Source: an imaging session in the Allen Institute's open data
# Inhibitory cells in area LM signal motion against the background, while those in V1 split both ways

When a small patch of dots moves across a moving background, the eye is given two directions and the angle between them. In this mouse, the parvalbumin (PV) inhibitory cells of the lateromedial visual area, LM, followed that angle. Averaged over directions, the more the patch opposed the background, the more active they became. PV cells in primary visual cortex (V1) watched the same spot at the same moment, and their average was flat. Some preferred conflict, others preferred agreement, and the two kinds cancelled.

The V1 cells held a second surprise. Full-screen drifting gratings, the standard way to drive visual cortex, left most of them less active than the blank screen just before. Moving dots drove them hard, and twice as hard while the mouse ran as while it stood still.

## The cells and the experiment

PV cells are fast-spiking interneurons that inhibit the cell bodies of nearby pyramidal neurons. Other work shows that they collect excitation from many neighbours and are usually broadly tuned (Kerlin et al., 2010; Hofer et al., 2011). Their summed activity tracks that of the pyramidal population almost linearly (Dipoppa et al., 2018). A PV cell is therefore both a source of inhibition and a rough gauge of the activity around it.

This 69-minute session from the Allen Institute's OpenScope programme imaged the calcium indicator GCaMP6s in PV cells of one 166-day-old male mouse. Four areas were recorded together, each at about 150 and 275 µm deep. There were 28 cells in V1, 24 in LM, 28 in the rostrolateral area (RL) and 24 in the posteromedial area (PM). Another 20 candidates were left out because they lay directly above or below a brighter cell and could be its optical ghost.

The mouse had no task and was an avid runner, moving for 87% of the session at a median speed of 39 cm/s. It saw small grating patches that mapped each cell's receptive field, the region of the screen it responds to. Two minutes each of one-second full-screen gratings, grey and black followed. Then came 2,024 one-second trials of moving dots: a central patch roughly 25° wide, a wide field, or both moving in different directions. On most trials either 60% or 100% of the dots moved together, a fraction called coherence.

Responses began within about a tenth of a second of stimulus onset. Below, a "rise" is the increase in fluorescence from just before a stimulus, as a percentage of the cell's baseline. Trials were only half a second apart, so each rise starts from a signal that is still fading. Uncertainties are standard errors across trials.

## 1. LM cells follow the angle between patch and background

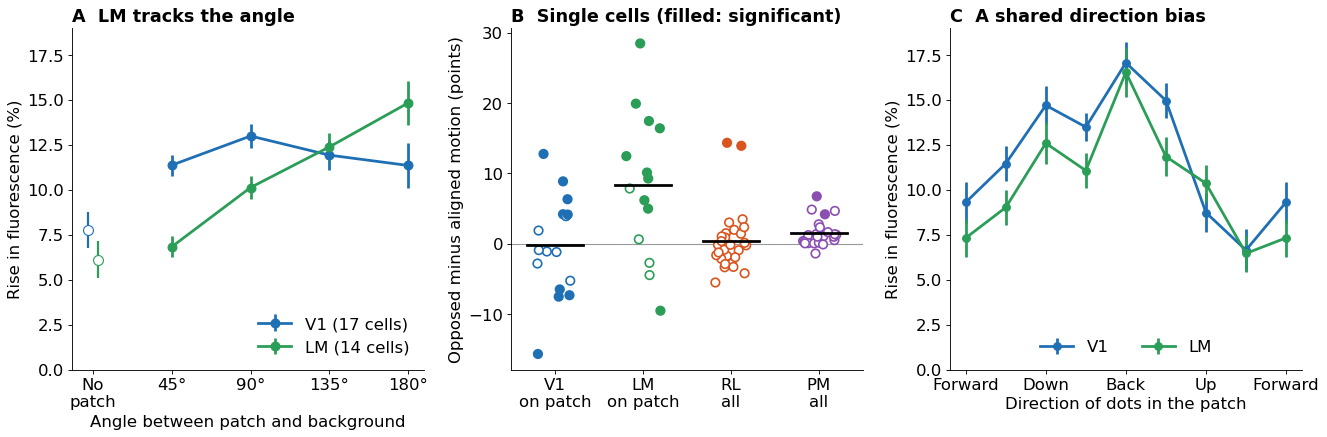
Fourteen LM cells and 17 V1 cells had receptive fields centred within 15° of the middle of the patch. With fully coherent dots, the LM cells rose by 6.8% when patch and background differed by 45°. They rose by 10.1% at 90°, 12.4% at 135° and 14.8% when the two were opposed (panel A). Uniform motion in the same background directions, with no patch, gave 6.1%.

V1 cells rose by 11–13% at every angle, against 7.8% for uniform motion. They registered that a patch was there, perhaps from dots appearing and vanishing at its rim, but their average did not report how different its motion was.

The LM effect was more than the sum of two direction preferences. With those accounted for, opposed motion added 8.3 ± 1.2 percentage points over aligned motion in LM, and −0.2 ± 1.1 in V1. The LM effect appeared in both halves of the dot trials and for both horizontal and vertical motion. Allowing for running, pupil size and eye movements left it at 8.6 points. It shrank to 3.1 points at 60% coherence, to 3.6 in LM cells that looked beside the patch, and to 0.4 in RL, whose cells looked elsewhere.

V1's flat average hid real preferences (panel B). Five of its cells significantly favoured opposition and four favoured agreement, whereas the count in LM was nine to one. In both areas, cells kept their preferences from the first half of the trials to the second (correlations of about 0.9). Opposition also lowered the V1 average by about 4 points for horizontal motion and raised it by as much for vertical motion. The tissue around the LM cells carried their signal too, but seven cells kept a significant effect after it was discounted.

The contrast between the areas came from the shallow cells. LM's effect was 13.9 points in its seven shallow cells and 2.8 in its seven deep ones, which were less well centred on the patch. Thirteen of the 17 V1 cells were deep, and at 1.5 points they were indistinguishable from deep LM. Area and depth are therefore partly entangled.

The probable mechanism is a direction-selective surround. Background motion suppresses excitatory cells tuned to the same direction, opposed motion escapes that suppression, and PV cells sum the result. In the mouse superior colliculus, excitatory cells show just this graded preference for opposed motion, while inhibitory cells are suppressed by any surround (Barchini et al., 2018). The LM inhibitory cells here resemble the collicular excitatory cells, as expected if they pool similar cortical neurons. That pooling is a guess, since no excitatory cells were recorded. Nor does the signal show that the mouse saw an object: mice are poor at separating figure from ground by opposed motion alone (Luongo et al., 2023).

## 2. Cells in V1 and LM share a preference for backward motion

PV cells that pooled a balanced mixture of inputs would have no favourite direction, or weak favourites scattered at random. Yet 14 of the 17 V1 cells and 10 of the 14 LM cells were tuned to the direction of the patch on its moving background. Of those 24 cells, 21 preferred a direction within 60° of front-to-back, taking the screen to be in its usual position beside the mouse.

Backward motion raised V1 cells by 17.1% and LM cells by 16.5%. Motion upward and forward raised them by only 6.6% and 6.5% (panel C above). The average preference pointed slightly downward, by 26° in V1 and 17° in LM, and was similar at 60% coherence. RL and PM cells were not tuned to the patch's direction, which argues against a brain-wide arousal reaction to one kind of trial.

In LM, this bias could outweigh the preference for opposition. A backward patch on a forward background raised the cells by 25%. A forward patch on a backward background raised them by 9%, no more than the backward background alone (12%).

Wide-field dots with no patch brought out the backward bias in LM and also in RL. With the patch alone, a much weaker stimulus, it was smaller in V1 and absent in LM. V1's preferred background direction was unstable, nearly opposite to its patch preference at full coherence but similar at 60%.

Front-to-back is the way the world streams past a running mouse. Another class of V1 interneuron, the VIP cell, favours this direction at low contrast (Millman et al., 2020). Broad pooling probably exposes a small imbalance in the local excitatory population, because individual preferences cancel and the shared one remains. This mouse stopped too rarely to show whether running brings it out.

## 3. V1 cells respond less to perfectly coherent motion than to noisy motion

Across trials with wide-field dots, V1 cells rose by 15.0% at 60% coherence and by 11.3% at 100%. Twenty-two of the 28 significantly preferred the noisier motion and three the cleaner. Dots with no common direction at all gave 13.5%. The gap between 60% and 100% was unchanged by allowing for running, pupil size and eye position.

The higher areas were more divided. In RL, 16 cells preferred noisy motion and 10 coherent motion, although the average favoured noise, by 16.5% to 11.7%. In LM the count was 13 to 9, and the average hardly changed.

Two familiar mechanisms would favour noise. A mixture of directions recruits more of the differently tuned neurons that feed a PV cell, and uniform motion should engage the strongest surround suppression. Without a patch, the V1 gap appeared in seven of eight directions. With a patch, it was large on backward backgrounds and absent on upward or forward ones. The pupil also varied by about 3% with background direction at full coherence, hinting that the dots were not always evenly spread. Part of this effect may belong to the display.

## 4. Full-screen gratings push V1 cells down, and their end releases them

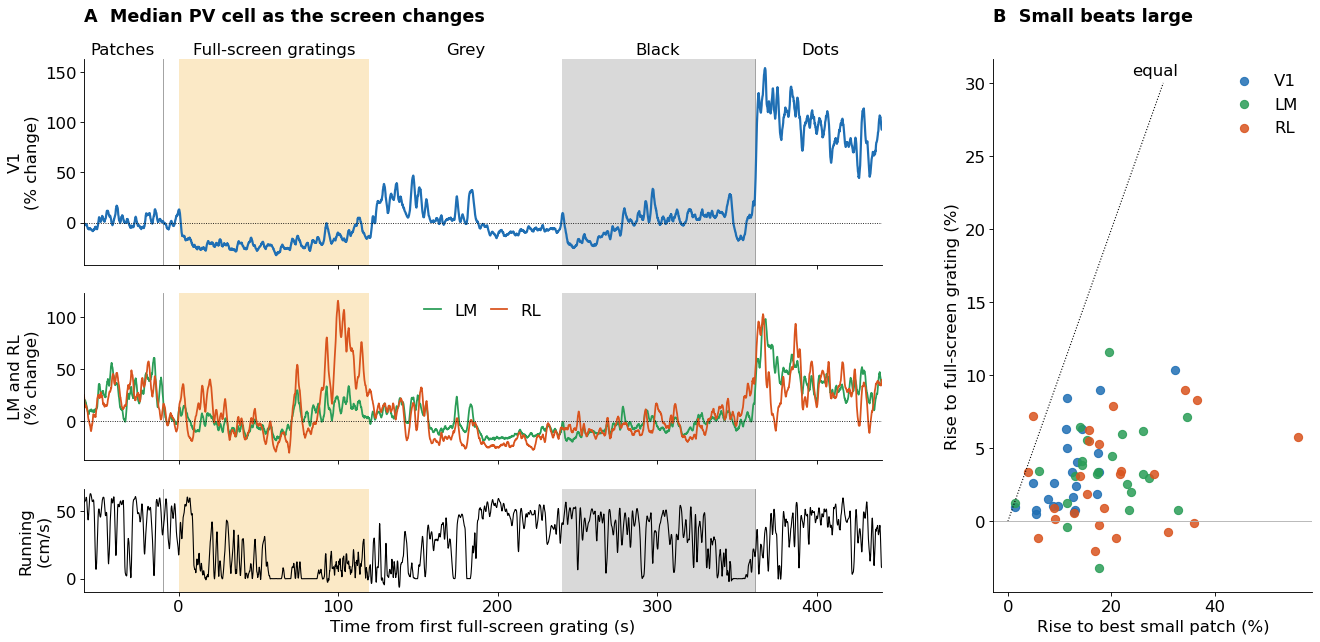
The best small grating patch, chosen and measured on separate trials, raised the median V1 cell by 12.5%. A full-screen grating of the same contrast, stripe width and speed raised it by only 2.6% over the same interval, or 4.7% on trials with running. Small beat large in 69 of the 70 cells with excitatory receptive fields in V1, LM and RL (panel B).

In V1, these small rises rode on a sustained fall (panel A). Over the two minutes of gratings, 22 of 28 cells were dimmer than in the preceding few seconds of grey, and the median cell was down 18%. LM stayed near its grey level, at +3%. RL surged 67% above grey late in the block, during jerky wheel movement that outlasted the surge. By comparison, the dot trials held the median V1 cell 63% above grey.

The mouse slowed during the gratings, but the fall came first. Between four and nine seconds into the block, V1 cells were already down 13%, while running speed had climbed from 42 to 55 cm/s. When the gratings ended, 26 of 28 cells rebounded, by a median of 34%, with little change in average speed. They overshot their earlier grey level for roughly half a minute, but the mouse was still slow, and later pauses on grey also lifted them. The block was shown only once, and grey was not a fixed reference. Against the last 45 seconds of the following grey period, when the mouse ran fast, the fall was only 4%.

Losing light also lowered V1 activity for a time. When the screen went from grey to black, 27 of 28 cells dimmed, by a median of 11% at unchanged running speed. They recovered within about 40 seconds while the screen stayed black.

PV cells are known to be suppressed by large stimuli. Somatostatin interneurons, which sum activity over a wide stretch of cortex, are a source of such surround suppression (Adesnik et al., 2012). A screen of identical stripes may engage this circuit so strongly that the local network, PV cells included, settles below its resting level. Size alone is not the explanation, because dots reversed the rule. All 17 V1 cells that looked at the dot patch were more active for the wide field than for the patch alone. Uniformity may be what matters, although wide-field dots also brightened a dark screen, enough to constrict the pupil.

## 5. A pause in running halves V1's response to dots

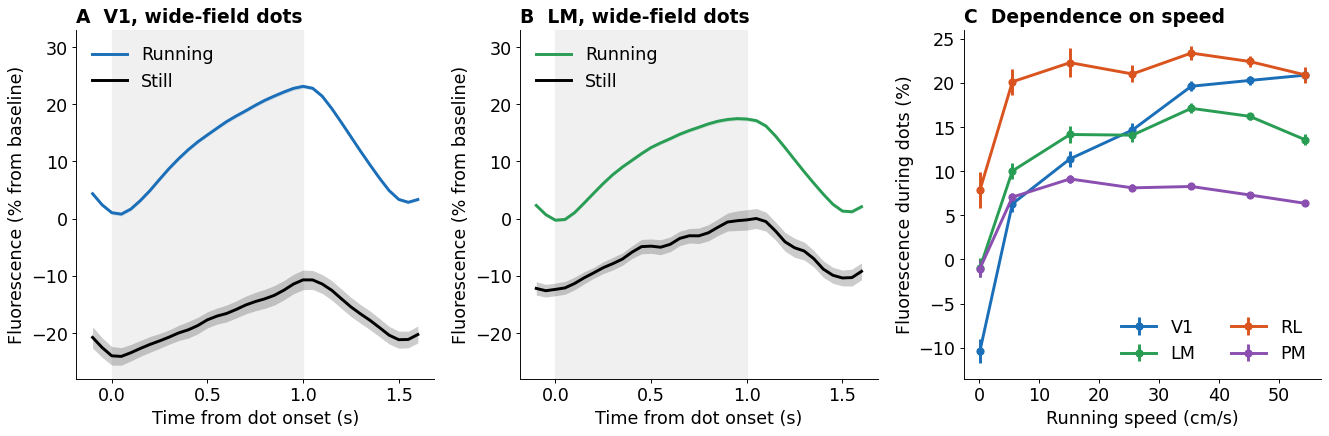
The mouse had been still for at least 1.5 seconds before 31 wide-field dot trials and stayed still through them, in 22 separate pauses. It ran through 1,193. Fluorescence sinks for a second or two after a stop, so responses here are the height of each peak above the troughs on either side. V1 cells responded by 19.6% during running and by 10.4 ± 0.7% during pauses, and all 28 responded less (panel A). LM and RL kept about two thirds of their response, falling from 15.8% to 10.4% (panel B) and from 16.7% to 11.5%.

The areas differed more clearly in their level between trials. Pauses lowered it by 26 points in V1, against 15 in LM and 12 in RL. Speed also mattered differently in each area (panel C). RL behaved like a switch and was near its full level below 10 cm/s. V1 kept climbing until about 35 cm/s. PM peaked at 10–20 cm/s and then declined.

Running trials matched to the pauses for pupil size or horizontal eye position still gave a 17% response in V1, although the pupil here mostly followed light rather than arousal. A shift in focus is unlikely, since nearly inert bright specks in the PM field dimmed by only 2% during pauses.

Stillness did not always quieten these cells. On the grey screen, 25 of the 28 V1 cells were brighter in the few slow spells than during fast running, by about a quarter. Other work likewise finds that locomotion increases the visual responses of PV cells (Pakan et al., 2016; Dipoppa et al., 2018), yet often lowers the activity of shallow ones on a grey screen (Dipoppa et al., 2018). Running probably raises the gain of the visually driven excitation that these cells collect.

## 6. Cells fluctuate together when they watch the same place

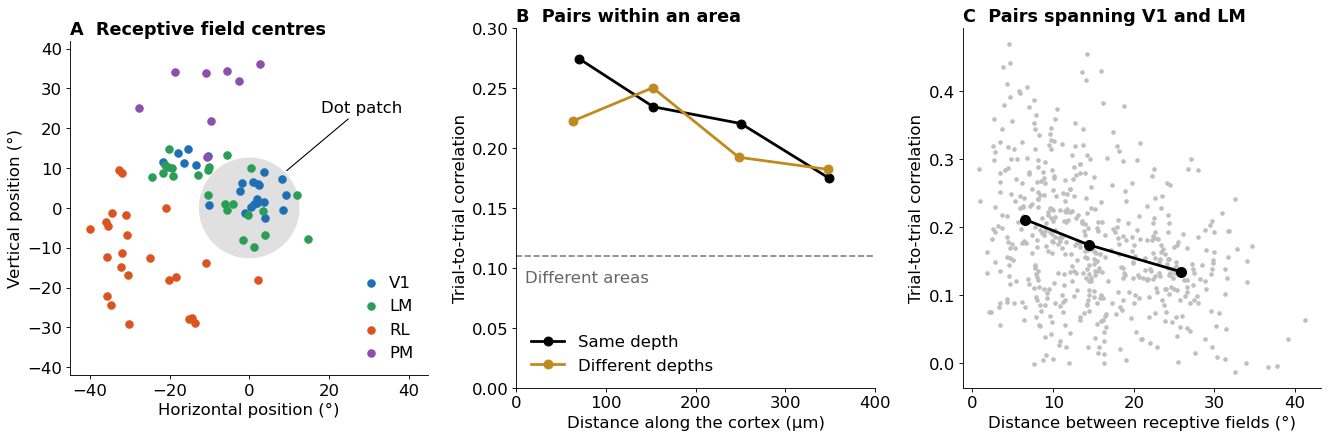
Seventy-eight of the 104 cells had a clear excitatory receptive field, typically 30–35° across at half height, a figure enlarged by the mapping patch and by eye movements. The V1 and LM cells looked near the centre of the screen, RL cells lower and to one side, and PM cells high up (panel A). Comparisons with RL and PM therefore mix area with place in the visual field.

The inhibitory map was orderly. A cell's position in the cortex predicted its receptive field centre, from the other cells alone, to within a median of 3–4° in V1, 5.3° in LM and 7.3° in RL.

In these three areas, cells also shared trial-to-trial fluctuations beyond those explained by stimulus condition and behaviour. Their correlation fell gently with distance, from 0.25 within 100 µm to 0.18 beyond 300 µm, and was 0.11 between areas (panel B). Depth made little difference overall: pairs in one plane and pairs 100–140 µm apart in depth both averaged 0.22.

Across the border between V1 and LM, what mattered was where the cells looked (panel C). Pairs with receptive fields within 10° of each other correlated at 0.21, about as strongly as pairs within one area. Pairs more than 20° apart correlated at 0.13. Seeing the same random dots could produce this, but a weaker form of the gradient persisted on blank screens, chiefly the black one. Reciprocal wiring between matching parts of the two maps probably contributes.

## 7. Nearly every cell responded to dots, but two preferred plain grey

Wide-field dots produced a significant rise in 103 of the 104 cells, and in 92 after the glow of the surrounding tissue was subtracted in full. Most of the doubtful cells were in PM, where many were dim and responses were the smallest, averaging 3.9% against 12–14% elsewhere. The one cell with no rise, also in PM, brightened after the dots vanished, as did one RL cell. The others began to fade within about 0.2 seconds of the end of the stimulus. Cells that never fire are easily missed by this kind of imaging, so the true responsive fraction may be lower.

Two deep V1 cells ran against the rest. Neither had an excitatory receptive field, and both were most active on plain grey. Gratings lowered them by 62% and 57%. The dot trials, which lifted their neighbours, held them 30% and 34% below their grey level. This recalls the "suppressed-by-contrast" neurons of the retina and thalamus, but the match is loose. Both rose on dot trials, by 8% and 11%, and the featureless black screen lowered them by 20% and 60%, so brightness may matter as well as pattern. Two cells cannot establish a subtype.

## What this suggests about the circuit

In this one mouse, V1's PV cells were most active for wide fields of noisy dots seen while running, and were quiet during uniform stripes. LM's PV cells depended somewhat less on running and added a graded signal for local motion that disagreed with its surroundings.

If PV cells mirror their excitatory neighbours, then one small, mainly shallow region of LM was weighting relative motion more heavily than the matching region of V1. Inhibition there would grow with motion contrast, perhaps keeping the response to it within bounds. It would not simply flag objects moving against a running mouse's backward flow, because the direction bias cancelled the effect in just that case. This reading rests on 14 LM cells and 17 V1 cells. It predicts that pyramidal cells in LM, shown the same dots, will favour opposed motion more consistently than those at the same depth in V1.

